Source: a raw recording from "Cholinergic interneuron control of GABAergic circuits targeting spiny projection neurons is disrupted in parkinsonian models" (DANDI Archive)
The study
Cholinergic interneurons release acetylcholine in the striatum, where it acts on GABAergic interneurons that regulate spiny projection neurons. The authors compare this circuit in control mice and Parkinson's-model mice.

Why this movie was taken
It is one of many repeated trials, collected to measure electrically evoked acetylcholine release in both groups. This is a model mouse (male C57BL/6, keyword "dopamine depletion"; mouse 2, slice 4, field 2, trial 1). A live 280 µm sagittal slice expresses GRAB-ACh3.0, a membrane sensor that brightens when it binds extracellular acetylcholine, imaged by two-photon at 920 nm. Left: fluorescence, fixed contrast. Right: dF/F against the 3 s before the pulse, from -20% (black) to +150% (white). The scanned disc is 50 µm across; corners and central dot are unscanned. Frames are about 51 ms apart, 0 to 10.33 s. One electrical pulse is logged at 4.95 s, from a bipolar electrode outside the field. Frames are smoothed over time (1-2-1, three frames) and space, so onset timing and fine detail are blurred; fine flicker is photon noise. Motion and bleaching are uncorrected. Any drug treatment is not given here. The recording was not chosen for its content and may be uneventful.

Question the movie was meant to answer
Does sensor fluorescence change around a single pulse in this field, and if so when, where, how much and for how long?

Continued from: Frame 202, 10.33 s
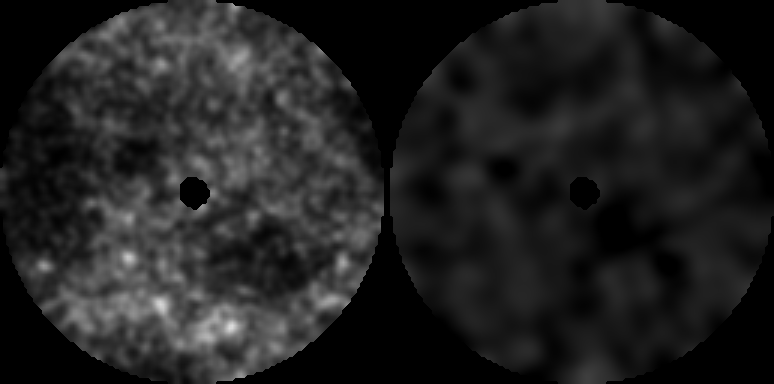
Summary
Striatal cholinergic interneurons spread dense axons through the neuropil, where released acetylcholine binds receptors and, here, GRAB-ACh3.0 until acetylcholinesterase and diffusion remove it. From 0 to about 4.83 s, the sensor showed no synchronised release, only a slow decline of a few percent that bleaching can explain; scattered release or steady tonic acetylcholine could be hidden. Around the 4.95 s pulse, many axons probably fired together: the sensor brightened near the field centre from 4.88 s, then across most neuropil by 4.99 s. The early start probably reflects temporal smoothing. The centre led both the rise and the fall by about 50 to 80 ms yet peaked no higher than the rim, and other fields of this study show the same lead in the rise, so it probably reflects a scan that reaches the centre last. Most responsive neuropil peaked at 4.99 to 5.04 s, too uniformly and quickly for diffusion from one central source. A soma-like oval rose about half as much, and a dim flank less. The signal then fell together across the field, halving by about 5.26 s, as acetylcholine was cleared and left the sensor. It was within a few percent of baseline by about 6.1 s and stayed there to 10.33 s, with no second field-wide release.

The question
Yes: sensor fluorescence rises around the single pulse. The rise is visible from 4.88 to 4.93 s, peaks at 4.99 to 5.04 s at about 62% dF/F on average (roughly 60 to 90% locally), and covers nearly all responsive neuropil. It remains near 45 to 55% at 5.14 s, 3 to 7% at 5.81 s, and is close to zero by about 6.1 s, with a decay constant of about 0.28 s. The movie answers whether, where, how much and how long clearly for this field. It answers onset only partly, because smoothing blurs it across the pulse. Single trials from two control fields of this study peak near 50 to 55% and decay with about 0.15 and 0.29 s, so this trial alone shows no effect of dopamine loss. Without drug information it also cannot prove that action potentials drove release.

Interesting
1. The dim flank responds weakly at 4.99 to 5.14 s. It may be a fibre bundle with few cholinergic release sites, or have little sensor above background. The map damps dim tissue and exaggerates the contrast: the core rises about 15% on the map but nearer 25 to 30% undamped, still less than half the neuropil's rise. I am confident of the weaker signal, not its cause. Saturating agonist would test sensor capacity, and staining for VAChT and myelin would identify the tissue.

2. The decline fits one exponential, without a visible tail. A control field decays about twice as fast with the same sensor, so unbinding alone is unlikely to set the pace here; clearance probably contributes. In other striatal slices, inhibiting acetylcholinesterase prolonged this sensor's signal [PMC13449880]. I am moderately sure of the shape, unsure of the mechanism. The same inhibition here, with brief acetylcholine puffs to measure sensor kinetics, would separate the two.

3. No clear dip or rebound follows the response. Tonic acetylcholine may be low or poorly reported, or the interneurons may not pause. In other slices the pause that follows thalamic excitation depends on dopamine receptors and is lost in parkinsonian mice made dyskinetic by L-DOPA [PMC12187130]. Confidence is low, since bleaching and noise could hide a few percent. Simultaneous cell-attached recording, a muscarinic antagonist to block the sensor, and averaged trials would help.

